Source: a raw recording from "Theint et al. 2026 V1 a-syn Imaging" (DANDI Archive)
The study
The authors inject alpha-synuclein pre-formed fibrils, which seed aggregates like those of Lewy body dementia, or a control solution into primary visual cortex (V1) of Thy1-jRGECO1a mice. Over the following months they image the awake mice through a cranial window, asking how the pathology affects spontaneous and visually evoked neuronal activity.

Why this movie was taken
It is one of many routine sessions, not chosen for what it shows, and may be uneventful. Mouse 641, awake and head-fixed, faces a black screen 3 months after injection; the file does not say which injection it got. Two-photon imaging of upper-layer V1. jRGECO1a, a red calcium indicator, brightens in neurons and their processes when they fire; it does not report aggregates. Left: fluorescence, fixed contrast. Right: same field, dF/F against each pixel's 30th percentile in this clip, 0% black to +78% white; faint flickering grain is photon noise. The clip is a 59.6 s excerpt (raw frames 660-1259 of 3000, 10 Hz), four averaged per frame, so 0.4 s per frame; brief events are blurred. Pixels are 1.1 µm. Frames were rigidly aligned; motion in depth remains and bleaching is uncorrected. No stimulus times are given.

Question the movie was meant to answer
Which neurons or processes, if any, change in calcium signal without patterned visual stimulation, when, and how strongly?

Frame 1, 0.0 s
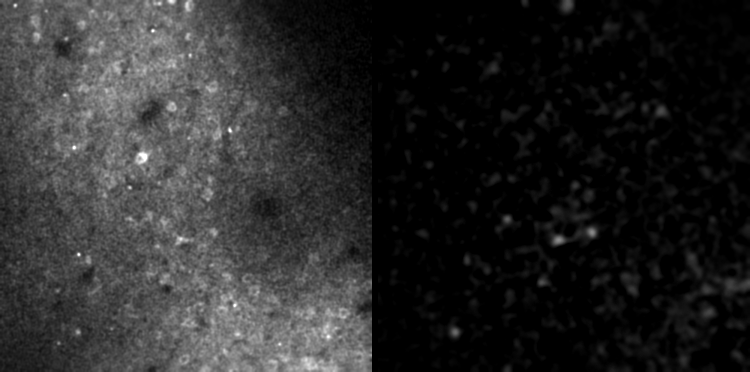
The upper layers of V1 are packed with excitatory pyramidal neurons, embedded in a neuropil of dendrites and axons and fed by blood vessels. When a neuron spikes, calcium enters through voltage-gated channels and binds jRGECO1a, which brightens quickly and dims with a half-decay of roughly 0.11–0.18 s in V1 cells of Thy1-jRGECO1a mice [PMC6181368]. Many labelled somata appear as rings, because a nuclear export signal keeps most of the indicator out of the nucleus. Unlabelled vessels probably account for the round dark gaps, and an overlying surface vessel may shade the dim region along one side. The compact bright specks could be jRGECO1a accumulated in lysosomes, as reported in these mice and after viral delivery [PMC6181368, PMC4846379], or autofluorescent material; they cannot be read as synuclein aggregates.

Even facing a black screen, awake V1 keeps firing through recurrent, thalamic and arousal-related input, and this ongoing activity is what the recording probes.

At the start the network is mostly quiet. The clearest exception is a pair of compact structures below mid-field, raised by very roughly 40–50% and joined by a faint strand that matches a bright process in the fluorescence image. They may be parts of one active neuron, or a neighbouring cell and dendrite. A few isolated spots are weakly raised. The brightest ring-shaped soma shows no rise, so its brightness probably reflects high resting calcium or expression.

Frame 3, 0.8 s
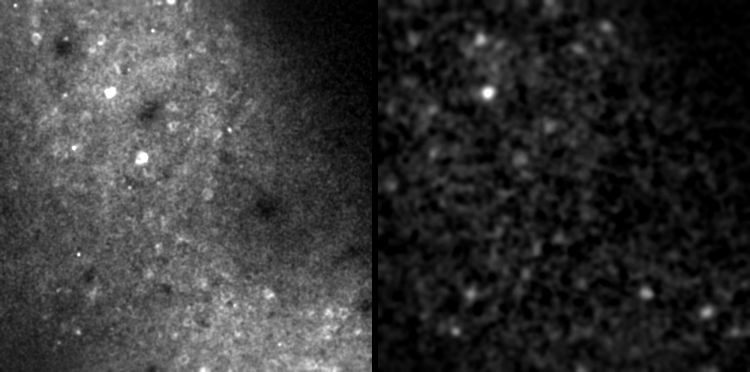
One pyramidal soma in the upper part of the field has probably begun to fire, most likely in a burst. It was indistinct at first, was up by about half as a ring at 0.4 s, and reached or passed the +78% display limit at 0.8 s. A rise over two successive frames fits calcium from several spikes adding up faster than it is cleared. Several scattered cells, including two in the lower bright region, are moderately raised by 0.8 s, while most somata stay near baseline, so recruitment is sparse.

A faint rise across the neuropil, about 6%, could reflect shared synaptic input or arousal, though a small depth shift may add to it, since some rings fade and the brightest soma now looks filled with only a weak dF/F rise. The earlier paired signal was lost within 0.4 s, while its process dimmed but stayed faintly visible. That is fast, but this indicator clears quickly enough for a few spikes to end this way, so firing and a change of focal plane both remain possible.

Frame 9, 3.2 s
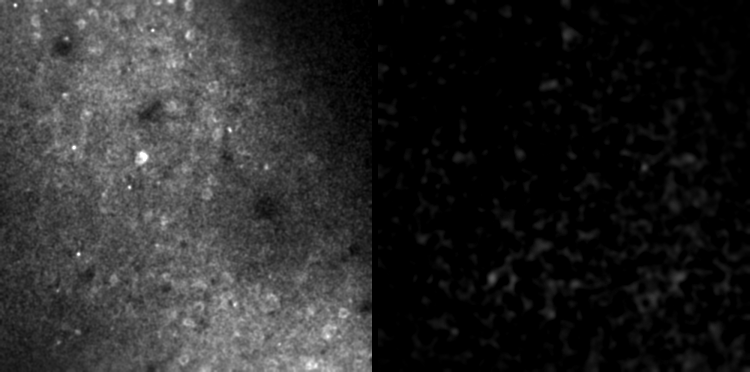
The network fires in brief, staggered single-cell events rather than together. The upper pyramidal soma's calcium fell to just under half of the display range by 1.2 s and close to baseline by 1.6 s. That stepwise decline fits clearance after a short burst, supporting firing. At 1.6 s another soma, in the lower bright region, probably fired: it stood out as a ring at or near the display limit, from baseline at 1.2 s, and was almost lost by 2.0 s, with a faint ring left. jRGECO1a in these mice loses half its signal in under 0.2 s [PMC6181368], so calcium clearance alone can explain that loss. A soma near the top edge rose strongly at the same time, to about four-fifths of the display range, and had roughly halved by 2.0 s.

Neuropil signal was broadly but weakly raised around 2.0–2.4 s, mainly in the upper half, then fell by 3.2 s, most strongly there, with no strongly active soma. Waning shared input could explain this. Tissue movement is possible too, since different rings come into view, but the compact specks keep their brightness through the 2.0–2.4 s rise, which argues against a simple change of focus. The brightest soma still shows no clear transient, supporting high resting fluorescence.

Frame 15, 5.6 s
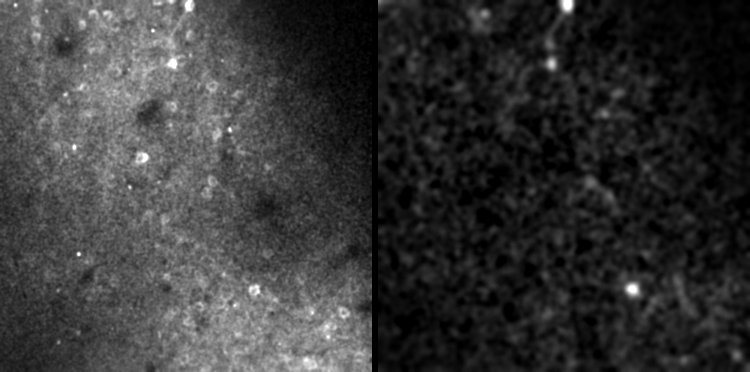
Two neurons now probably fire within the same 0.4 s, qualifying my earlier picture of purely staggered activity. One soma at the top edge and one in the lower bright region go from near baseline at 5.2 s to at or near the +78% display limit at 5.6 s. The lower one is the same cell that fired at 1.6 s, again as a ring, so it bursts repeatedly. The two lie about 320 µm apart, so shared input is likelier than a purely local spread between them. A thin process, probably a dendrite, brightens between the top-edge soma and a second compact structure below it, itself strongly raised. That structure may belong to the same neuron or be a neighbouring cell.

Before this, one soma left of the brightest cell rose moderately at 4.4 s, weakened at 4.8 s and was lost by 5.2 s, consistent with a short burst and calcium clearance.

Neuropil signal rose weakly around 4.0 s, ebbed by 4.8 s and is now raised by about 7%, with faint processes picked out. Shared arousal or recurrent input could link the firing. However, the brightest soma now shows its nucleus more clearly, so a depth shift may contribute, and only persistence or decay can settle how much.

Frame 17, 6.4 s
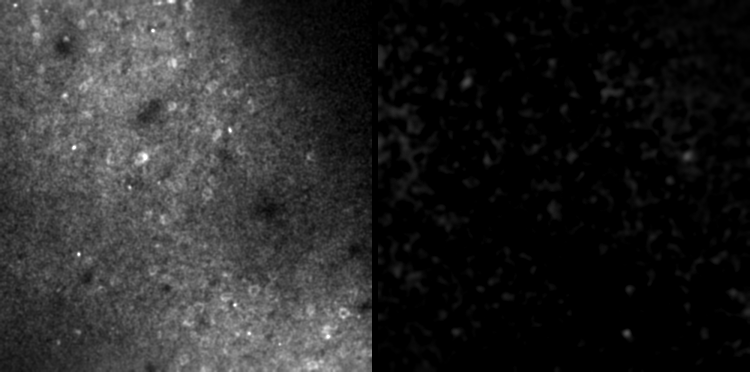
The paired activity ends and the network falls back to quiet, leaving no strongly active soma. The lower-region soma drops from at or near the display limit to roughly two-thirds of it at 6.0 s, still as a ring, and to about a fifth at 6.4 s. This graded decline fits calcium being cleared after a short burst and strengthens the case that it fired. The top-edge soma and its connecting process are almost lost by 6.0 s, while the compact structure below fades more slowly. That mismatch suggests two separate cells or a partial loss of focus, so whether they form one neuron remains open.

Neuropil signal also falls in two steps, to below baseline across much of the field. Shared input may have waned. The brightest soma dims with it but keeps a visible nucleus, as at 5.6 s, so its shape gives no clear sign of a depth shift here. A compact speck in the lower region appears with a weak dF/F rise that need not reflect calcium.

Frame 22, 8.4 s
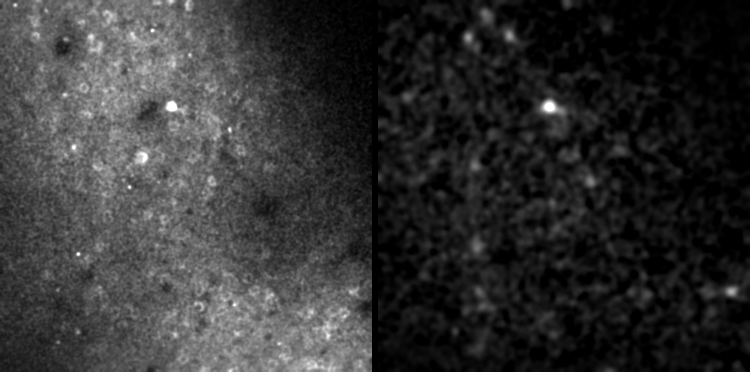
One pyramidal soma beside the upper vessel gap has almost certainly just fired strongly, probably in a burst. It was a dim ring at 6.4 s and near baseline at 8.0 s, then passed the +78% display limit at 8.4 s as a solid disc with a short, fainter extension, probably a proximal dendrite. Because the cell was already visible, a depth shift alone is unlikely to explain this jump. The filled look may simply be display saturation hiding the nucleus. A soma at the edge of the lower bright region and a few near the top are moderately raised too. Just before, at 8.0 s, a soma at the bottom corner and the top-edge soma active at 5.6 s had both risen to around 70% of the display range.

Earlier, a soma on the dim flank rose moderately at 6.8 s, weakened at 7.2 s and was lost by 7.6 s, consistent with a few spikes. Several scattered somata were briefly raised at 7.2 s.

Neuropil sank to about 10% below its usual level by 7.6 s, then recovered weakly and broadly from 8.0 s. The compact specks, which should not follow calcium, kept their brightness through that dip, so a drop in ongoing input fits it better than lost focus. The brightest soma dimmed with the field and still has no clear transient.

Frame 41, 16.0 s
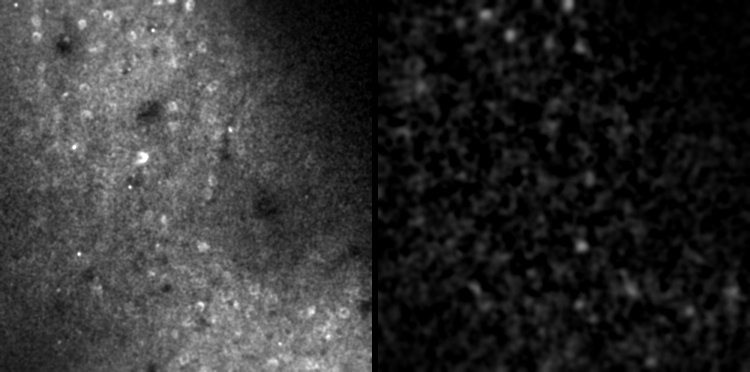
The network stays sparse, with isolated strong bursts, one weak field-wide rise and no sustained recruitment. The soma beside the vessel gap is still above the display limit at 8.8 s, then near baseline by 9.6 s with its ring visible, so calcium clearance explains the loss and firing is now well supported. At 8.8 s the soma at the edge of the lower bright region, moderate at 8.4 s, also reaches the limit and is back to about half by 9.2 s.

At 10.0 s neuropil rises by about 9% across the field, with several scattered somata raised, then ebbs within 0.4 s, as a brief pulse of shared input would look. A soma at the bottom corner, the one seen at 8.0 s, then builds at 11.6 s, nears the limit at 12.0 s and fades over 12.4–13.6 s, probably a longer burst. Another, above the lower region, is strongly raised only at 14.0 s. At 15.6 s the upper half brightens with several moderate somata.

Some cells return. One soma above the lower region is raised at 10.8–11.2 s and again at 15.6–16.0 s; another rises at 12.0–12.4 and 14.4–14.8 s. Two top-edge somata raised at 8.4 s are raised together again now. These could be repeated firing or shared input, though returning focal planes remain possible. The brightest soma rises only weakly around 11 s.

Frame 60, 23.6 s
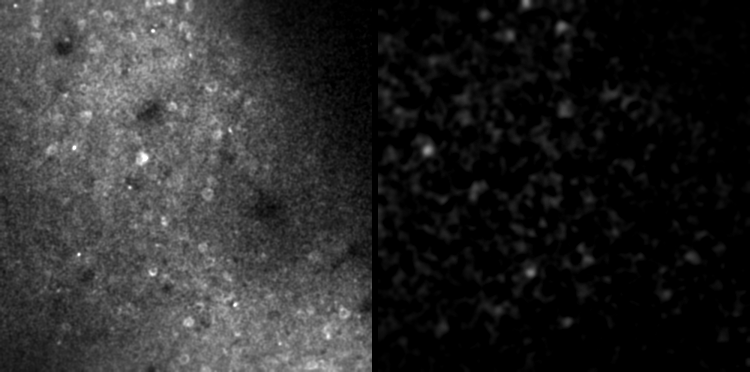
The strongest event here is a paired burst. At 16.4 s the lower-region soma that fired at 1.6 and 5.6 s and the top-edge soma that fired with it at 5.6 s both reach the display limit again, about 320 µm apart. The lower soma still holds about 70% of the display range at 16.8 s as a ring, then is lost, the same graded decline as before. The same two distant cells firing together twice suggests a shared input or a common ensemble, though this does not prove a connection.

A soma near the bottom edge follows, raised at 17.2 s, stronger at 17.6 s with a faint extension that may be a proximal dendrite, and weak at 18.0 s. Neuropil is low at 17.2 s, so a cell can evidently fire without a field-wide rise.

At 18.4 s neuropil is broadly but weakly raised, with several moderate patches in the upper half; the compact specks as a group do not rise with it, so shared input probably contributes. Single somata then rise in turn: one in the lower region at 20.4–20.8 s, one beside the vessel gap at 21.2 s. At 22.8–23.2 s a soma low in the field and the recurring one above the lower region are strongly raised together, and both have dropped by 23.6 s, when two other ring-shaped somata are moderate.

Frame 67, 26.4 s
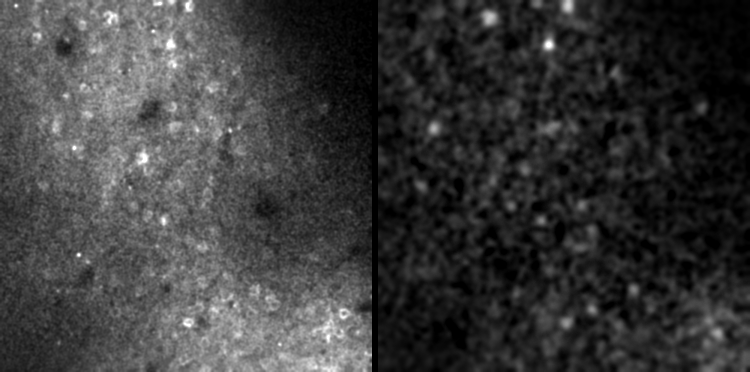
Several neurons probably fire brief, separate bursts, then a field-wide rise appears. A soma below the brightest cell is moderately raised at 24.0 s, stronger at 24.4 s and weak at 24.8 s, with a smaller return at 25.2 s. A top-edge soma nears the display limit at 24.0 s only. The recurring soma above the lower bright region is raised at 24.0–24.4 s, sags at 24.8 s, then rises to about 80% at 25.2 s together with a neighbour below it, and both are lost by 25.6 s. With an indicator that clears this fast, each return most likely means new spikes. At 24.8 s a bottom-edge soma reaches or nears the display limit as a filled disc while neuropil is mostly low, again suggesting strong firing without field-wide recruitment; it is lost by 25.6 s.

The network is quiet at 25.6–26.0 s. At 26.4 s neuropil rises by about 9%, with strong signals in top-edge somata, including the one that fired at 5.6 and 16.4 s, and a diffuse patch in the lower corner. Its lower partner is not strongly raised. Shared arousal-related input could do this. The image was softened at 26.0 s and new rings appear at 26.4 s, so movement may contribute, although the compact specks remain. Persistence with later decay would favour real firing.

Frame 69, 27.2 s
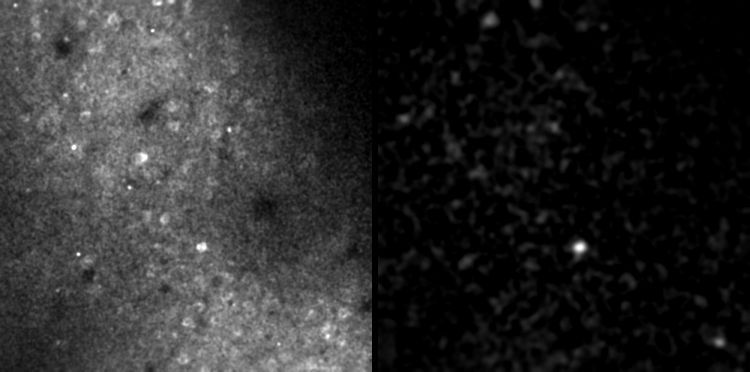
One pyramidal soma just above the lower bright region, the one that rose at 24.0 and 25.2 s, has very probably fired its strongest burst so far. It is near baseline at 26.4 s, at or near the display limit at 26.8 s, and still there at 27.2 s, now with a short, faint extension that may be a proximal dendrite. Sustained calcium across two frames suggests continued spiking outpacing clearance, since jRGECO1a would otherwise lose most of its signal within 0.4 s. The signal holds while the neuropil drops below baseline across most of the field, so this cell is not simply following a field-wide brightening or shared drive.

The broad rise at 26.4 s was brief, weakening at 26.8 s and gone by 27.2 s. Of its strongest top-edge somata, one faded over the two frames, as calcium clearance could produce, while others became weak and one partly returned. Calcium clearance after a brief shared input can account for this; movement may contribute where rings fade. A moderate spot near the lower corner at 27.2 s remains ambiguous.

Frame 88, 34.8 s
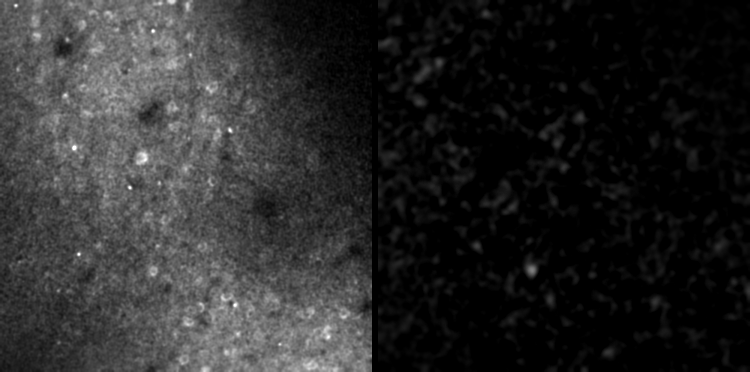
The network falls into a short field-wide lull, then returns to sparse firing. Neuropil sinks to about 10% below its usual level by 28.0 s and recovers by 28.4 s. The compact specks almost hold their brightness through it, so ongoing input probably drops. The soma that burst at 26.8–27.2 s loses its signal within this lull. It is then moderately raised, at about half of the display range, from 28.4 to 29.2 s and near baseline by 29.6 s, which probably means a few further spikes rather than slow clearance.

At 29.2 s a ring-shaped soma above and to its left, already visible, jumps to the display limit and is lost by 29.6 s, the strongest burst of this interval. At 31.6 s one soma above the lower region rises to about 90%; it was moderate at 30.8–31.2 s and is moderate again at 34.8 s. Its ring is hard to see in between, so repeated firing and a returning focal plane remain unresolved for the weaker rises.

At 32.4 s neuropil rises weakly, mainly in the upper half. A soma near the upper corner is strongly raised, and one beside the vessel gap moderately so; both are lost by 33.6 s. Shared input could recruit them together. A soma left of the brightest cell is then moderate at 33.6 s and lost by 34.8 s, probably a brief burst.

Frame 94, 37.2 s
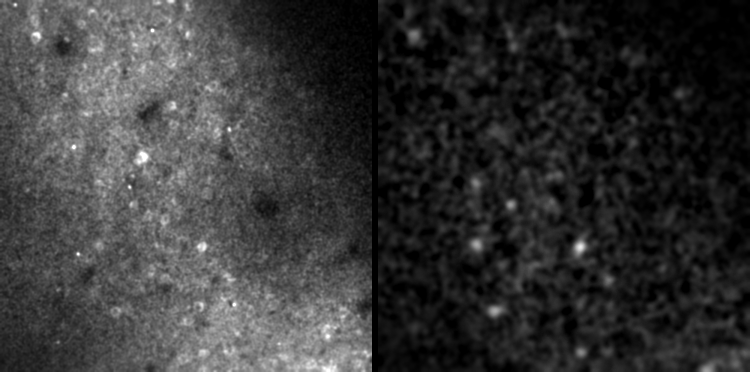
Several neurons are probably recruited together after a lull, the clearest cluster of neighbouring cells so far. Neuropil sinks to about 7% below its usual level at 36.4 s while the compact specks stay steady. By 36.8 s one soma above the lower bright region, the cell that burst at 26.8 s, is near the display limit, and a dim soma to its left and a compact spot between and above them are moderately raised. All three persist at 37.2 s, with the left soma stronger, as a short burst or continued spiking could produce. Two more somata, one near the upper corner and one toward the bottom, join as neuropil rises by about 7%.

Shared recurrent or arousal-related input could explain this. The brightest soma changes shape and a speck beside it rises, so movement may contribute to the later signals, but the first three were already up before that rise.

Earlier, a lower-region soma rises at 35.2 s and decays by 36.0 s, fitting a brief burst. The recurrent soma, raised at 34.8 s, returns weakly at 36.0 s as its ring reappears, which favours a returning focal plane.

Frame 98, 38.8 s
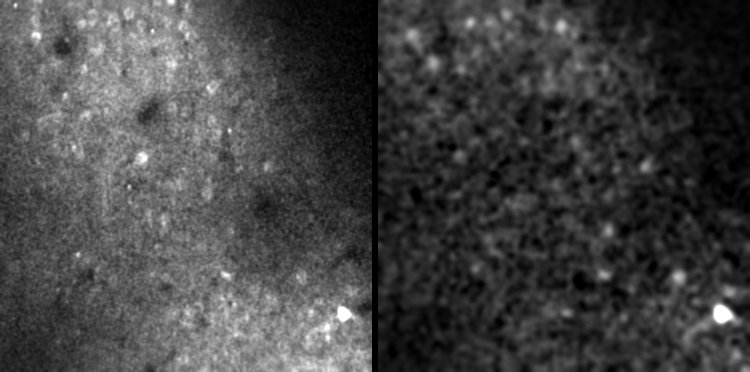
One neuron at the far edge of the lower bright region almost certainly fires one of the strongest bursts so far. Its ring is visible and moderately raised at 38.4 s, then exceeds the +78% display limit at 38.8 s as a filled body. Because the ring was already in view, a depth shift alone cannot explain this. A curved process beside it brightens too, probably a dendrite carrying calcium from back-propagating spikes, though it could belong to a neighbour.

A soma just above it is weakly raised at 37.6–38.0 s, peaks near the limit at 38.4 s and falls as its neighbour peaks, so the two fire in sequence. A top-edge soma also builds from 38.0 to the limit at 38.4 s, then partly decays.

The earlier group largely disappears by 37.6 s, as fast as calcium clearance allows. At 38.8 s neuropil rises by about 15%, the largest field-wide increase so far, and a dozen scattered somata are at least moderately raised with it. This looks like the onset of a population event, probably driven by shared input such as arousal. The compact specks dim while everything else brightens, so tissue movement accompanies it, as a moving animal would produce, but movement alone would not brighten cells and neuropil together.

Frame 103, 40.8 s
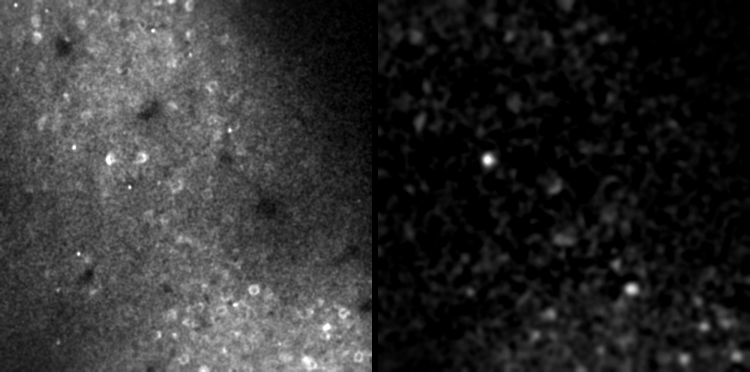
The network enters its broadest co-activation so far. From 39.2 to 40.4 s neuropil stays 9–14% above its usual level, and seven to twelve somata at a time stand well above their surroundings, including cells at the top edge, the upper corner, mid-field and the bottom edge as well as in the lower region. Shared input is the likeliest cause, such as arousal, although running alone barely drove excitatory V1 cells in darkness in other work [PMC5030095]. Frames are softened and the compact specks dimmer, so movement accompanies it and individual weaker cells may be focal.

The far-edge soma stays above the display limit from 38.8 to 40.0 s, far longer than this indicator holds signal after a single spike, so it keeps spiking. It falls to about two-thirds at 40.4 s and a quarter at 40.8 s, with its ring visible, as clearance predicts.

Two touching somata at the lower region's upper edge both pass the limit at 39.2 s. One fades; the other, the lower cell of the 5.6 and 16.4 s pairs, sags at 40.0 s and saturates again at 40.4 s, when its top-edge partner and a bottom-edge soma also saturate. At 40.8 s neuropil drops back to its usual level, the lower soma is still high, and a soma left of the brightest cell jumps from moderate to the limit.

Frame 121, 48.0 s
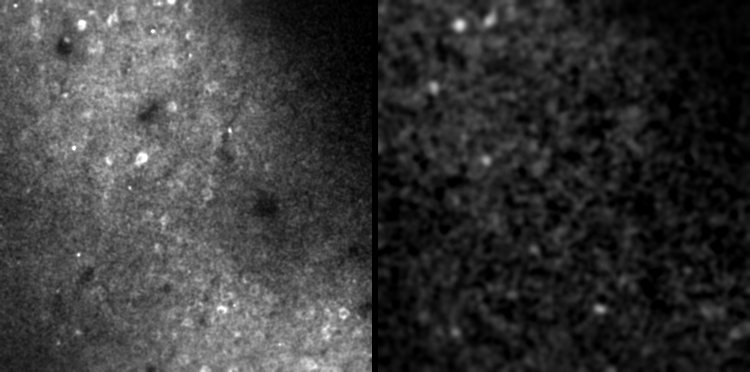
The population event gives way to the deepest lull of the clip, while a few neurons keep firing. The soma left of the brightest cell and the lower-region soma both stay near the display limit until 41.6 s. Neuropil then sinks to about 11% below its usual level by 42.8 s; the lower soma drops out, and the left soma falls to about 40% at 42.0 s and is undetectable at 42.8 s. The compact specks dim slightly too, so reduced input probably dominates, with some change of focus.

The left soma then returns, at about two-thirds at 43.2 s, near the limit at 43.6 s, sagging to about half by 44.4 s, near background at moments such as 46.4 s, and up again to 90% at 47.2 s. Because jRGECO1a clears within a few tenths of a second, these repeated rises suggest recurring bursts rather than slow clearance, though a held shift in focus after the movement could help reveal the cell.

At 44.8 s four scattered somata, one of them on the left flank, rise strongly together as neuropil recovers by about 6%, and most are lost by 45.2 s. A soma above and to the left of the recurring cell is raised from 44.0 s, peaks at 45.6 s and returns at 47.2 s. At 48.0 s neuropil is raised by about 8%, mainly in the upper half, with two strong top-edge structures and a lower-region soma.

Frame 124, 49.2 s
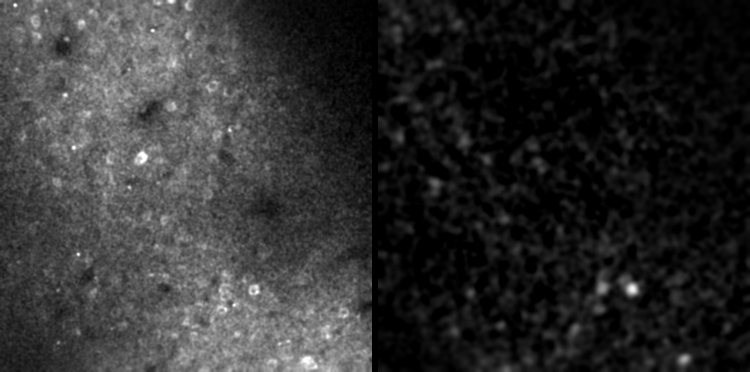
The network shifts from the scattered upper-field signals to a small group in the lower bright region. One soma there, the cell that has fired repeatedly since 1.6 s, very probably bursts again: its faint ring is weakly raised at 48.8 s and near the display limit at 49.2 s. Because the ring was already in view, a depth shift alone is unlikely to explain this. A neighbour below and to its left is raised first, at 48.8 s, and weaker at 49.2 s; another soma to the left and one near the bottom edge are moderately raised too. Neuropil falls below baseline across most of the upper half, so a field-wide rise does not drive this group, though local recurrent input could.

The recurring soma left of the brightest cell holds at 48.4 s, then is close to background by 48.8–49.2 s, compatible with spiking ending. A soma just above it rises at 48.4 s, peaks moderately at 48.8 s and fades, fitting a brief burst, and one above the lower region is raised only at 48.4 s. The top-edge signals are almost lost by 48.4 s as neuropil ebbs, which this fast indicator allows once spiking stops.

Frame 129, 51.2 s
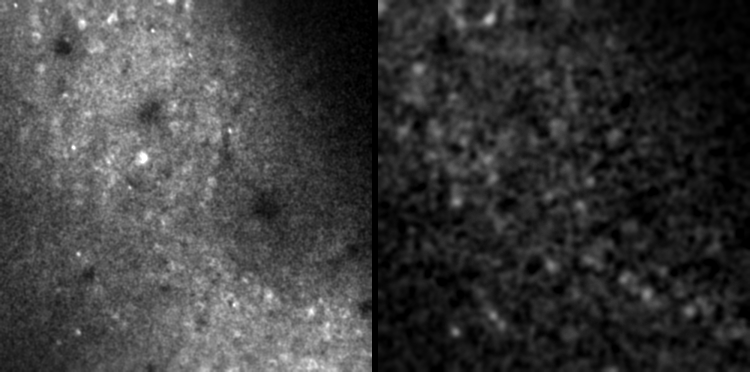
The small group in the lower bright region strengthens, then falls silent. The soma that fired at 49.2 s holds near the display limit at 49.6 s. Its neighbour below and to its left, already raised at 48.0 and 48.8 s and visible as a ring, now jumps to a similar level, so it very probably fires as well. By 50.0 s the first is down to under half of the display range and the second to about two-thirds; both are lost by 50.4 s. The bottom-edge soma stays moderately raised until 50.0 s and fades by 50.8 s. All three declines fit calcium clearance. The two neighbours are active in overlapping bouts with no fixed order, which fits shared or mutual drive but does not show that one triggers the other.

Two compact sources near the brightest cell rise moderately at 49.6–50.0 s, then fade as neuropil sinks a little below its usual level at 50.4 s. The compact specks do not dim with it, so the cells probably just fall silent as input wanes. By 51.2 s neuropil is raised by about 10%, mainly in the upper half, with moderate-to-strong top-edge structures. Shared arousal-related input could drive this; softer rings in the lower region suggest that movement contributes.

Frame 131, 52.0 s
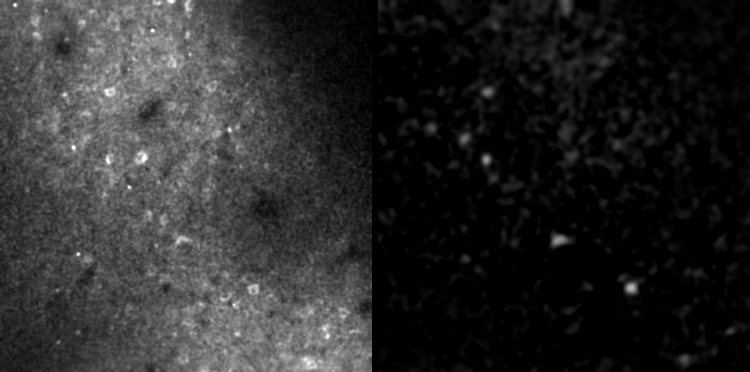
Several scattered neurons probably fire nearly together, the broadest strong co-activation since the event at 39.2–40.4 s, and then begin clearing calcium. By 51.6 s three somata pass or reach the display limit: the top-edge soma, the repeatedly firing soma at the upper edge of the lower bright region, and one near the bottom edge. These are the same three cells that saturated together at 40.4 s. A fourth, in the upper left part of the field, also reaches or comes close to the limit.

By 52.0 s the lower region's soma is down to roughly two-thirds of the display range and the other three are weak. Many of the same rings stay in view at 52.0 s, so the falls mostly reflect calcium clearance, and firing is well supported. Shared input to a recurring ensemble could explain the synchrony, with neuropil about 10% above its usual level at 51.6 s.

A branched structure above the lower region, perhaps a soma with dendrites, is raised at 51.6 and 52.0 s. It is the larger member of the pair seen at 0.0 s, with the same process, so this neuron probably has recurrent activity. The soma left of the brightest cell strengthens again, and a neighbour above it rises, while neuropil sinks below baseline, suggesting renewed local firing, though their returning rings keep focal change possible.

